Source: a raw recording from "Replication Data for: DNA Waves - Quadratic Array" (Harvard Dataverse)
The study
Cell-free polymer physics. Purified, fluorescently stained DNA is driven by pressure through a microfluidic channel holding a square array of fixed micropillars and filmed. DNA length (1 to about 166 kbp), concentration, buffer and pressure vary between recordings, so that flow can be compared across conditions. No cells or enzymes are present.

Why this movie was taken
It is the 750 mbar recording (nominal, from the file name) of phage lambda DNA (48.5 kbp), 400 ng/uL in 5x TE with beta-mercaptoethanol (inferred 3%); the same solution was filmed at other pressures. Widefield fluorescence, 10x, single panel. Grey is DNA-bound dye (YOYO-1 per the paper); brightness roughly follows local DNA amount and illumination. Pillars (pitch about 18 µm) and walls are dark. Field: inferred mid-array, about 1.60 µm/pixel (inferred), about 819 µm across. 225 consecutive raw frames, 21.0 ms apart, exposure 19 ms, from 4.38 to 9.09 s of a 60 s recording. Contrast is fixed within this movie (gamma 0.8) but not comparable between movies. When pressure was switched on or off and the flow direction along the channel are not recorded. Fluid can pass several pillars between frames, so apparent motion may mislead; single molecules are not resolved. The excerpt was not chosen for its content and may be uneventful.

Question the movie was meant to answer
How is DNA fluorescence distributed across the pillar array at this pressure, and does the distribution change over time?

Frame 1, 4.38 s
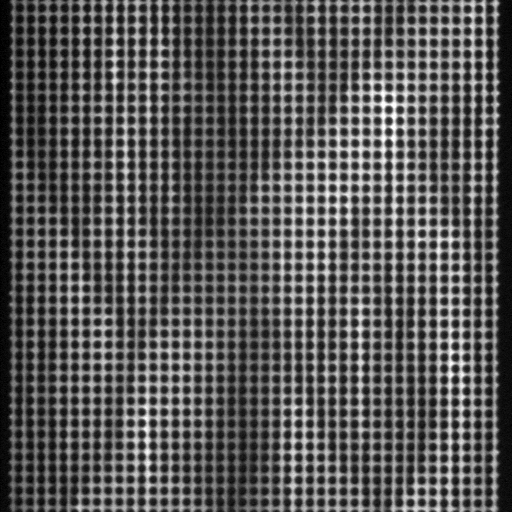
The system is a crowded solution of phage lambda DNA being pushed through a forest of fixed pillars. Each 48.5 kbp molecule is about 16 µm long when stretched, close to one pillar pitch, but at rest it relaxes into a coil roughly a micrometre across. At 400 ng/µL, about four times the concentration at which such coils begin to overlap (PMC10893274), the molecules interpenetrate and the liquid should be viscoelastic. Flow squeezing between and around pillars stretches the chains, and they pull back as they relax. In other polymer solutions, once stretching outpaces relaxation, this elastic tension destabilises flow even without inertia. The recording probes whether 750 mbar leaves the DNA evenly spread or gathers it into patterns that shift.

The DNA is already unevenly distributed. DNA-rich streaks follow individual lanes between pillar columns over many pillars, and a broad DNA-rich region slants across several lanes. In that region DNA also fills the gaps between successive pillars of a column; beside the streaks these gaps stay darker, as expected of the DNA-depleted dead zones reported between pillars in square arrays (PMC10893274). A DNA-poor band runs nearly the full visible length left of the midline. Contrast between neighbouring lanes is too sharp for uneven illumination. The lengthwise streaks suggest flow along the side walls, probably elastically unstable, though one frame cannot show motion.

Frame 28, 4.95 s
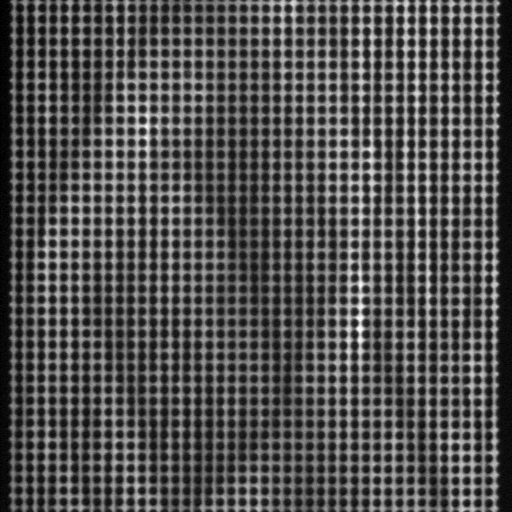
The DNA is organised into concentration waves that travel through the array. One DNA-rich patch stays in nearly the same lanes left of the midline while it moves about 27 pillars along the side walls in 0.57 s, roughly 0.85 mm/s. The large slanting patch moves the same way and leaves the field, while others enter behind it. The DNA-poor band is also reshaped: DNA fills its leading part, and the rest becomes shorter and slanted.

The patches keep oblique fronts spanning many lanes, so neighbouring lanes probably interact through stretched, overlapping chains. Similar waves of concentrated, extended DNA have been reported in square pillar arrays and attributed to elastic effects. This movement supports an elastic instability but does not show chain stretching, and the fluid may move faster than the pattern. A bright streak right of the midline seems to persist, yet a later patch arrives in that lane, so the DNA there is probably replaced.

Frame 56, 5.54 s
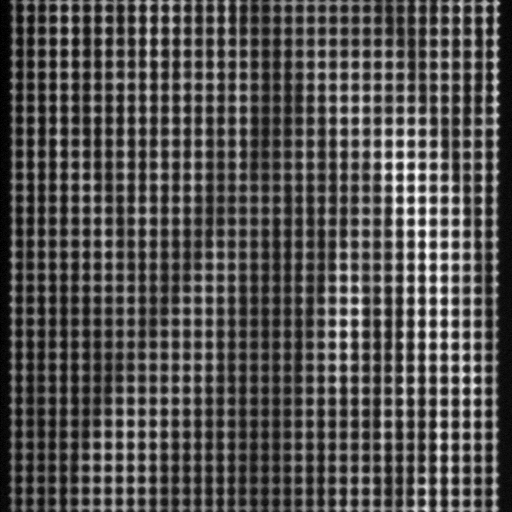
A new wave of DNA enters the lanes toward the right-hand wall, so the array repeatedly redistributes its DNA. The earlier left-hand patch leaves, and the narrow streak right of the midline disperses within about 0.1 s. The larger DNA-rich patch then advances about 17 pillars in 0.3 s, roughly 1 mm/s. Its oblique front spans many lanes and drifts slightly toward the wall, while a weaker limb trails behind on its midline side, across a DNA-poorer strip. Because the streak vanished before new DNA filled its lanes, those lanes favour enrichment only intermittently.

If the fluid moves at a similar speed, inertia is negligible at pillar scale (Reynolds number about 0.01 or less). The relaxation time reported for this lambda DNA is 1.43 s (PMC10893274), long enough for a chain to pass some 70 pillars, so chains should stay deformed from one pillar to the next. Elastic tension thus remains the likeliest driver. Within the patch, DNA brightens somewhat more in the gaps between successive pillars than in the open lanes, so part of the enrichment probably lies in zones that are otherwise depleted. Near the midline, the DNA-poor band re-forms along most of the field, probably as the complement of the flanking enrichment.

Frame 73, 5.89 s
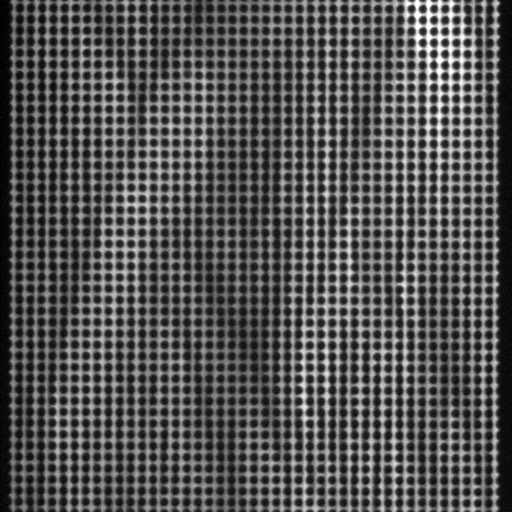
Two mirrored DNA-rich waves now travel together, one on each side of the DNA-poor midline band. Each leads near the midline and trails toward its own side wall, making a rough chevron that points along the direction of travel. The right-hand patch advances about 13 pillars in 0.3 s (roughly 0.8 mm/s) and drifts outward. Its tail thins while its front stays bright, and lanes it filled near the wall become DNA-poor. The left-hand wave moves about 16 pillars in 0.35 s (roughly 0.8 mm/s), also shifting outward, so both arms keep the same pace. DNA is thus redistributed as the waves travel, not carried as a fixed load.

The mirrored slant suggests collective organisation across lanes, probably through chain tension, and in other square arrays such waves form a repeating diamond pattern of two opposite tilts (PMC10893274). Faster flow near the midline could also tilt the fronts. The weaker right-hand limb disperses by about 5.7 s without leaving the field. A new, streakier patch then enters right of the midline, with enrichment confined to narrow lanes, as if coupling between lanes were still weak there.

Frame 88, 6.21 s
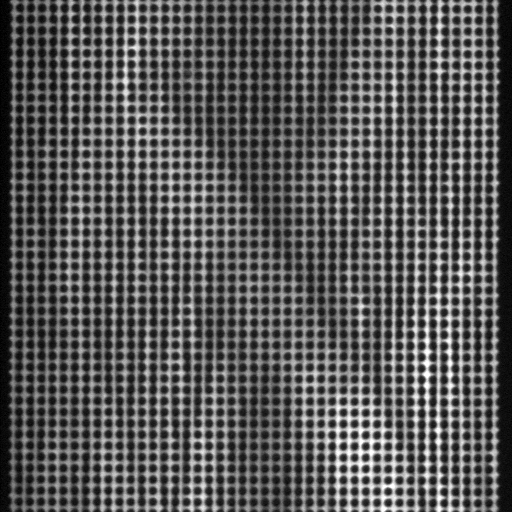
The paired waves reorganise, ending a mirrored chevron that had been present since about 5.4 s. The right-hand wave leaves the field by about 6.0 s, while a new DNA-rich limb enters and slants across the midline, leading on the left and trailing toward the right-hand wall. It fills part of the DNA-poor band and bends the rest into a wedge, so the midline is not permanently depleted. A fixed speed peak there would not tilt one front straight across it, which weakens that explanation and favours coupling between lanes, probably through chain tension.

The streaky patch right of the midline disperses by about 6.0 s, as enrichment appears in previously DNA-poor lanes nearer the wall. The limb's trailing part enters as a dense core that stays within one to three lanes and advances at the limb's own pace, about 8 pillars in 0.17 s (roughly 0.8 mm/s). It brightens while entering, which could mean local concentration, though denser DNA may simply be arriving.

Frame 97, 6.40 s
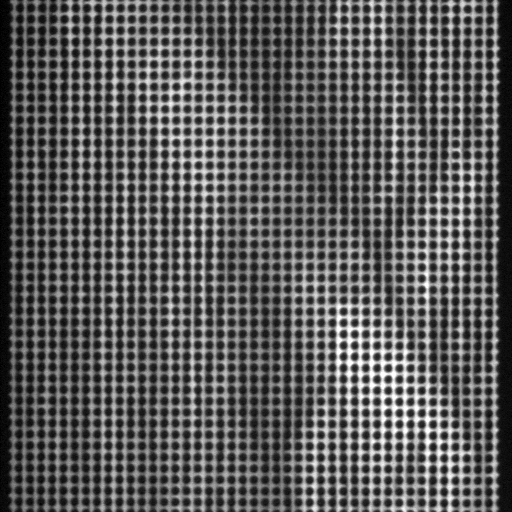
The right-hand DNA wave grows into a compact, DNA-rich patch as it travels. Its leading corner advances about 8 pillars in 0.19 s (roughly 0.75 mm/s), and its dense area enlarges behind that corner as more of the wave comes into the field. DNA is either being concentrated locally or arriving already dense; brightness cannot separate these. The midline-side edge near this corner stays in nearly the same lanes while later parts enter closer to the wall, so an oblique front can appear to move sideways without DNA crossing lanes.

The narrow enriched streaks ahead of the patch, nearer the wall, thin in their inner lanes but do not vanish. Beside the wall they run on downstream at about the patch's own pace as an enriched band of the opposite tilt, leaving DNA-poor lanes between it and the patch's outer front. Waves of both tilts thus coexist here and meet near the wall, which points to organisation across lanes, though the tension that would couple them is not visible. The limb across the midline also moves forward, and the DNA-poor band lengthens behind it, so the midline refilled only temporarily.

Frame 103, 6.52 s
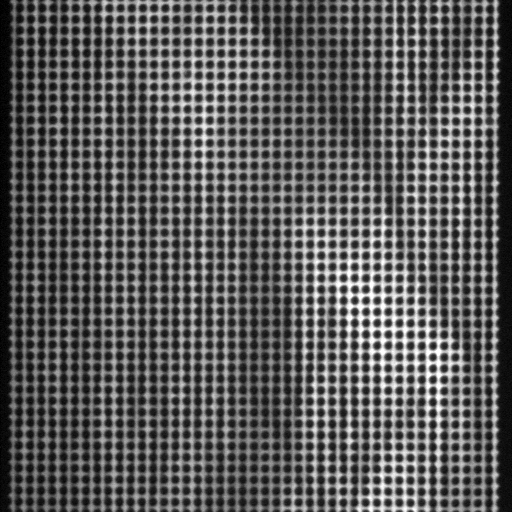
The right-hand DNA wave keeps its dense state and enlarges as it travels. Its bright core advances about 7 pillars in 0.13 s (roughly 1 mm/s), staying in nearly the same lanes, and more lanes and pillars behind it become strongly enriched. The wedge of DNA-poor fluid ahead of it moves roughly 6 pillars (about 0.85 mm/s), so core and front travel at similar rates, the core perhaps slightly faster. The whole pattern thus moves forward together, and the extra enrichment is either DNA collecting in the wave or denser DNA arriving behind the front. Chains need not relax in this time, since the relaxation time reported for this DNA is 1.43 s (PMC10893274).

The wave's midline-side border is now nearly parallel to the flow, with DNA-rich lanes directly beside the DNA-poor band, so little DNA appears to mix sideways at this timescale. The band's upstream end is refilling, and another DNA-rich patch enters behind the wave, continuing the succession.

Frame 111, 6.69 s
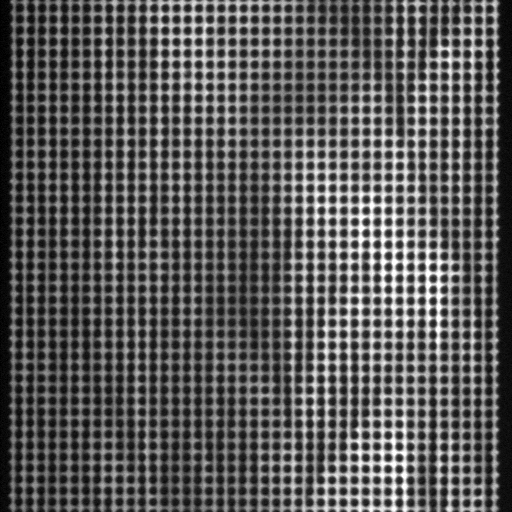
The right-hand DNA wave travels mostly intact, with modest reshaping. Its outer leading corner stays in nearly the same lanes and advances about 7 to 8 pillars in 0.17 s (roughly 0.8 mm/s), with the bright core moving along behind it at the same pace. The enriched patch left of the midline and the rear of the DNA-poor band advance 6 to 7 pillars, so rich and poor regions travel at similar speeds, as they would if carried by the flow.

Diffusion cannot erase this pattern in transit. Even an isolated lambda coil, at about 0.5 µm²/s, would need minutes to cross one pitch. Persistence alone is thus weak evidence for chain tension; sudden gathering or dispersal demands flow rearrangement.

Upstream, DNA fills midline lanes behind the band, while a new DNA-poor stretch appears farther left. Depletion has changed lanes, and another DNA-rich patch follows on the right.

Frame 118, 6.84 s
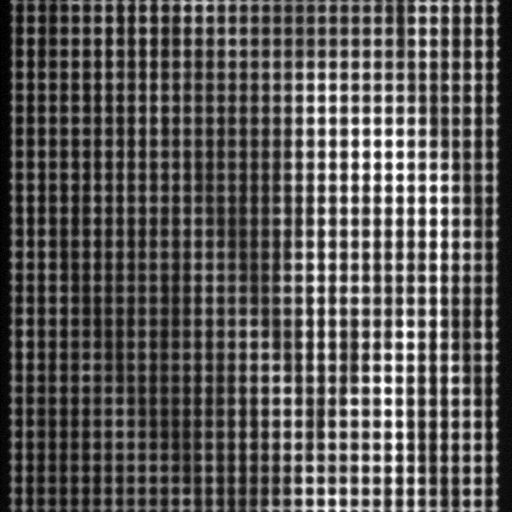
The right-hand DNA wave passes through the array as a broad, DNA-rich body and fills out at its front. Its outer leading corner stays in nearly the same lanes while advancing about 7 to 8 pillars in 0.15 s (roughly 0.9 mm/s). The midline-side front keeps pace and brightens, so the dense state has not decayed. Denser DNA arriving from behind or brighter illumination could explain the gain without new local concentration.

A narrow DNA-poor streak ahead of the wave also advances about 7 pillars in the same lane. Rich and poor features, broad and narrow, therefore move together in this interval. That looks like carriage by the flow, although the fluid's own speed is not seen and a wave state passed from pillar to pillar could move the same way.

Behind the wave, the following DNA-rich patch closes much of the gap and partly merges with it. The midline DNA-poor band shortens, while depletion farther left moves forward and lengthens. With the left-hand patch nearly gone, enrichment is now one-sided, so mirrored waves are not a fixed arrangement.

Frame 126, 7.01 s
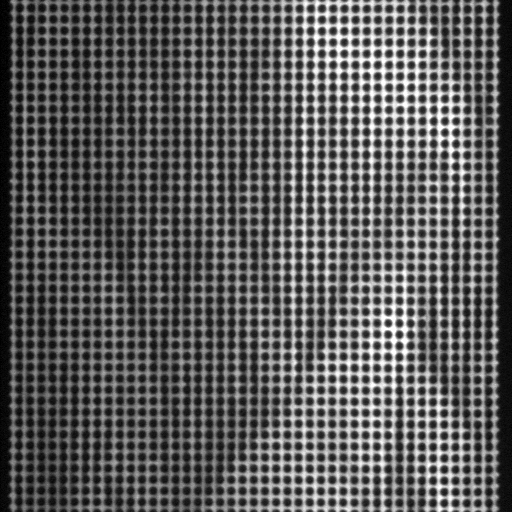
The leading right-hand DNA wave moves on and opens away from the patch behind it, so their partial merging did not last. Its front leaves the field, while its outer bright edge advances about 5 to 8 pillars in 0.17 s (roughly 0.5 to 0.9 mm/s, depending on whether its brightest point or whole edge is followed) and shifts one or two lanes toward the wall. Moderately filled lanes now separate it from the following patch, whose bright core advances about 7 pillars (roughly 0.8 mm/s). Similar speeds suggest that both move with the flow.

The following patch now has a roughly chevron-shaped front with its tip well right of the midline. One limb trails back past the midline, and DNA-poor streaks border the other side. A fixed speed peak at the channel centre would not put the tip there, so the flow is probably uneven and shifting across lanes, consistent with elastic instability. The old midline depletion loses its sharp border, while lanes to its left remain DNA-poor.

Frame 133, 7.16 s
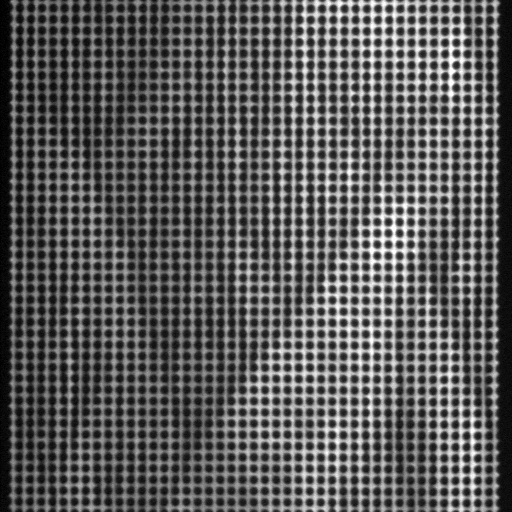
The following right-hand DNA wave stretches along the flow because its lanes advance at unequal rates. Its bright core stays in nearly the same lanes and moves about 8 pillars in 0.15 s (roughly 1 mm/s), while the midline-side limb's front edge gains only 5 or 6 (about 0.7 mm/s). That difference makes the limb steeper. Carriage by uneven flow explains this without local concentration, although elastic tension probably causes the unevenness.

Behind the core, a DNA-poor streak widens from about one lane to two or three and separates the main body from a new DNA-rich streak near the right wall. Diffusion is far too slow to do this, so either flow is rearranging across lanes or a wider depleted region is being carried in.

Left of the midline, moderately enriched DNA now fills lanes nearer the left wall, leaving a DNA-poor wedge between the two sides. Two-sided enrichment thus begins to return, but weakly and unequally.

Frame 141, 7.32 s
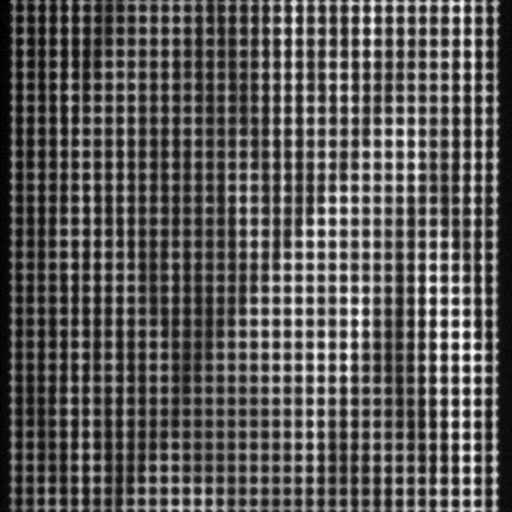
The DNA wave right of the midline loses its dense core as it travels, and a second wave beside the right-hand wall becomes the richest region. The fading core advances about 8 pillars in 0.16 s (roughly 0.9 mm/s), while the midline-side edge gains about 7, so these parts move at nearly the same rate. The core's dimming could reflect DNA spreading along the flow or weaker illumination downstream.

The near-wall streak widens to about four or five lanes and its front gains about 9 pillars (roughly 0.9 to 1 mm/s), little more than the core does. Between the two waves, the DNA-poor streak moves along by about 8 pillars as its wider rear arrives. This favours arrival of a wider depleted region over fresh rearrangement here.

Left of the midline, the depleted wedge advances only 4 or 5 pillars, and a new DNA-rich patch enters behind it. Enrichment is thus again returning on both sides.

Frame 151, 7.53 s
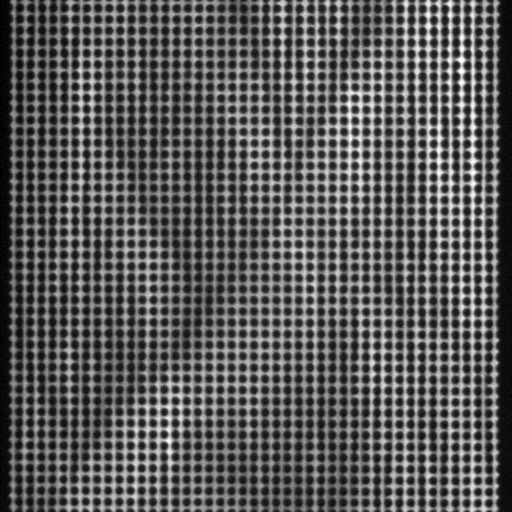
The DNA shifts toward the left of the channel as the right-hand waves run downstream and thin out. The right-hand core's leading edge leaves the field at about 0.85 mm/s. Behind it a narrow bright remnant, only a few lanes wide, gains roughly 15 pillars in 0.21 s (about 1.3 mm/s), faster than the broad fronts around it. Much of the wave behind evens out to moderate brightness. DNA confined to a few open lanes may therefore travel faster than the oblique waves, though a brightness peak forming farther along an existing streak would look the same.

The near-wall wave draws out from a broad patch into narrow, lane-bound streaks, and the DNA-poor streak beside it narrows and nearly disappears. Unequal lane speeds and arriving DNA probably both contribute; diffusion is too slow.

Left of the midline, the entering DNA-rich patch brightens behind an oblique front that gains only about 6 pillars. The depleted wedge's tip moves about 3, probably because that boundary is reshaped as DNA passes. Upstream, a new DNA-poor region enters right of the midline. The dominant enrichment is thus changing sides, consistent with an unsteady, probably elastic instability.

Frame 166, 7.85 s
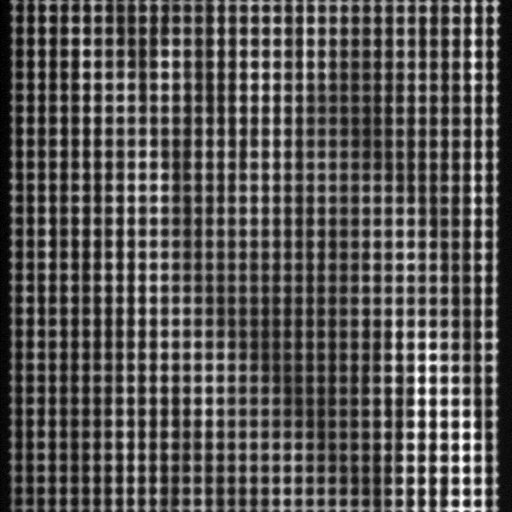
The DNA's shift toward the left is brief: by 7.85 s the densest wave lies against the right-hand wall. The left-hand patch first advances about 7 to 9 pillars in 0.13 s (roughly 1 mm/s or slightly more) behind its oblique front, keeping up with the rest of the pattern. By about 7.7 s it has drawn out into streaks following a few lanes, then it dims. The depleted wedge beside it shrinks to one or two lanes. Stretching by unequal lane speeds, together with arriving DNA, could explain both changes.

The old right-hand core leaves the field, and DNA-poor fluid takes over its lanes. From about 7.7 s a new patch enters near the right wall. Its bright edge gains roughly 10 pillars in 0.1 s (about 1.6 mm/s), but it grows brighter as it comes in, and its pattern as a whole moves at about 1.2 mm/s, so the edge speed mixes brightening with transport. A DNA-poor limb slants beside it, leading near the midline.

The densest waves thus lie on different sides at different times. This irregular switching fits an unsteady, probably elastic instability better than a fixed arrangement of favoured lanes, although tension itself remains unseen.

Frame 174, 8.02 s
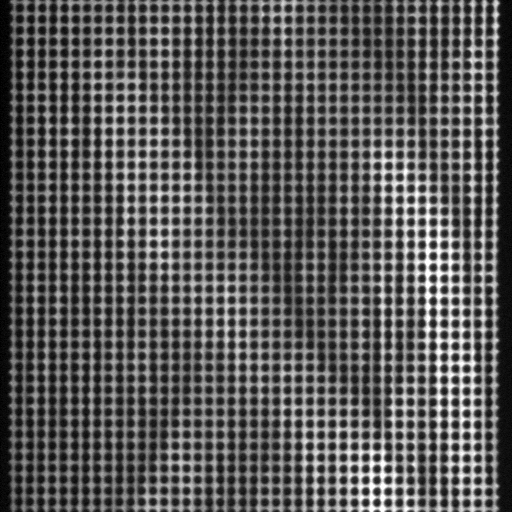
The DNA sorts into parallel oblique waves: a rich band from the left lanes back across the midline, a depleted band, and a second rich band toward the right-hand wall. All lead on the left and trail to the right. As before, a fixed central speed peak would not tilt both sides alike, so this favours collective organisation, probably elastic.

The right-hand wave draws out from a broad patch into a long band a few lanes wide. Its bright leading part gains about 14 pillars in 0.17 s (nominally 1.5 mm/s), but its faint forerunner gains only about 7 to 9, and the depleted band and left-hand wave about 7 (roughly 0.75 mm/s). The core therefore brightens into an existing front, so this nominal speed is not pure transport and is weak evidence for fast lanes. DNA may be gathering there, or illumination may differ.

From about 7.9 s another DNA-rich patch enters right of the midline, closing the depleted band from behind.

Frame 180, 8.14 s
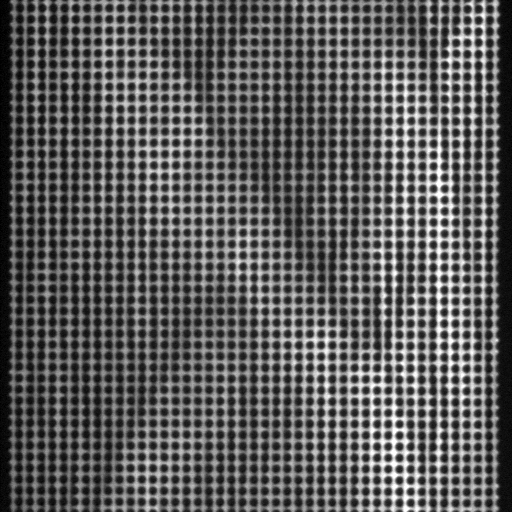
The oblique DNA waves now travel together at similar speeds, so the pattern mainly translates along the flow. The depleted band's rear tip, the front of the patch behind it and the left-hand wave each gain about 5 to 7 pillars in 0.13 s (roughly 0.7 to 1 mm/s). The right-hand wave's leading corner gains about 6, so its faster apparent advance before 8.0 s was probably mostly brightening.

That right-hand core now dims and frays into lane-bound streaks, while moderate enrichment spreads across neighbouring lanes. DNA is probably redistributing under uneven flow. Weaker downstream illumination could contribute, but DNA near the right wall brightens at least as far downstream. The depleted tip also splits into narrow streaks separated by a DNA-rich lane, suggesting unequal arrival along adjacent lanes.

Upstream on the left, enriched DNA enters with the opposite tilt, leading toward the midline. The shared slant therefore never included every wave, which keeps the picture one of shifting, probably elastic, organisation.

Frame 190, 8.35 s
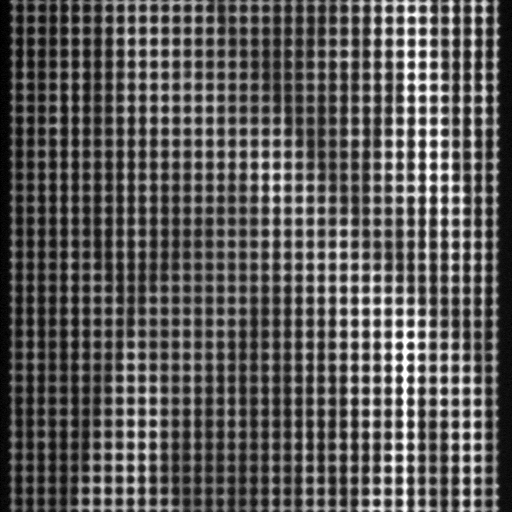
The pattern again mainly translates along the flow, and the DNA returns to a lopsided mirrored arrangement. On the right, the oblique front behind the depleted band advances about 10 pillars in 0.21 s (roughly 0.85 mm/s) across several lanes. Its slant survives, so these lanes move at similar rates. The split depleted streaks at the band's rear largely fill in, probably as DNA-rich fluid arrives in those lanes.

Behind the front, the dense DNA moves forward about 9 pillars and sharpens into a bright core with a tail only a lane or two wide. Either denser DNA is arriving or chains are gathering there; brightness cannot separate these. The older right-hand wave narrows but stays bright far downstream, so weaker illumination there does not readily explain its earlier dimming.

Left of the midline, the oppositely tilted patch advances about 7 pillars and brightens, leaving DNA-poor lanes between the two arms. Recurrence of this uneven chevron suggests intermittent organisation across lanes, probably elastic, although carriage alone could preserve a pattern formed upstream.

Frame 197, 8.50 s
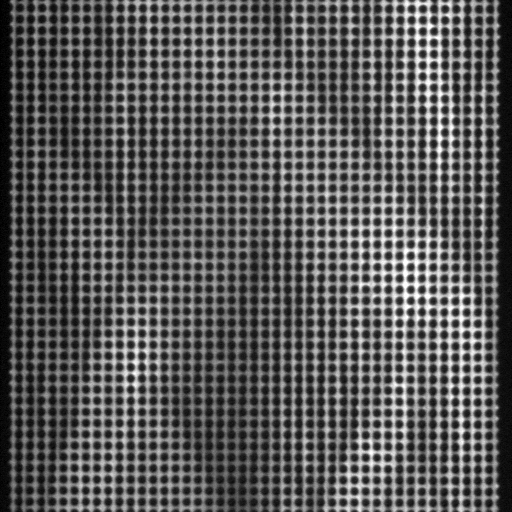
The two arms of the uneven chevron travel on together while DNA-poor fluid deepens between them, so midline depletion is returning. The right-hand core and the front's midline-side end advance about 6 to 7 pillars in 0.15 s (roughly 0.7 to 0.85 mm/s), and the left-hand patch gains about 6 or 7. Rigid movement of the whole pattern thus still dominates.

The sharp right-hand core lasts only briefly. It broadens and dims as its narrow tail thins, and enriched DNA now extends behind it toward the right wall. Another DNA-rich limb enters closer to the midline, successive parts appearing in lanes farther inward, so the tail splits around moderately filled lanes. DNA could be spreading under uneven flow, but arrival of an already branched pattern would look similar; diffusion is too slow for either change.

Downstream, the older near-wall wave draws out into one or two bright lanes. Lane-to-lane rearrangement therefore continues within the moving pattern, probably driven by chain tension, which remains unseen.

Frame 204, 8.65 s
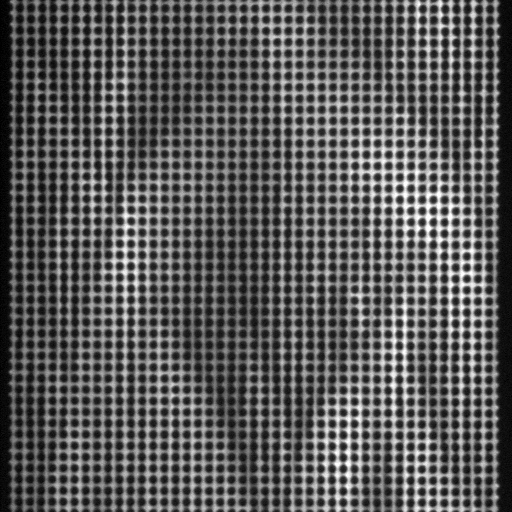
The two sides of the array now carry DNA at different apparent rates, so the chevron is deforming rather than moving intact. The left-hand patch gains roughly 10 pillars in 0.15 s (about 1.2 mm/s) and thins to a dense core a few lanes wide, closing on the depleted strip ahead, which gains only 6 or 7. On the right, the front and its brightest part both gain about 6 or 7 (roughly 0.8 mm/s), and the brightest part shifts a lane or two wallward, leaving a longer oblique band. That sideways shift need not mean DNA crosses lanes, since enrichment can move along a tilted front. Uneven flow, probably driven by elastic tension, would explain the deformation.

The midline depletion I described as deepening was mostly a passing pocket: its rear has entered and tapers to a few lanes as moderately enriched DNA follows from the left. Right of the midline, the inner limb draws into a narrow streak while a compact DNA-rich patch arrives behind it, in lanes farther inward.

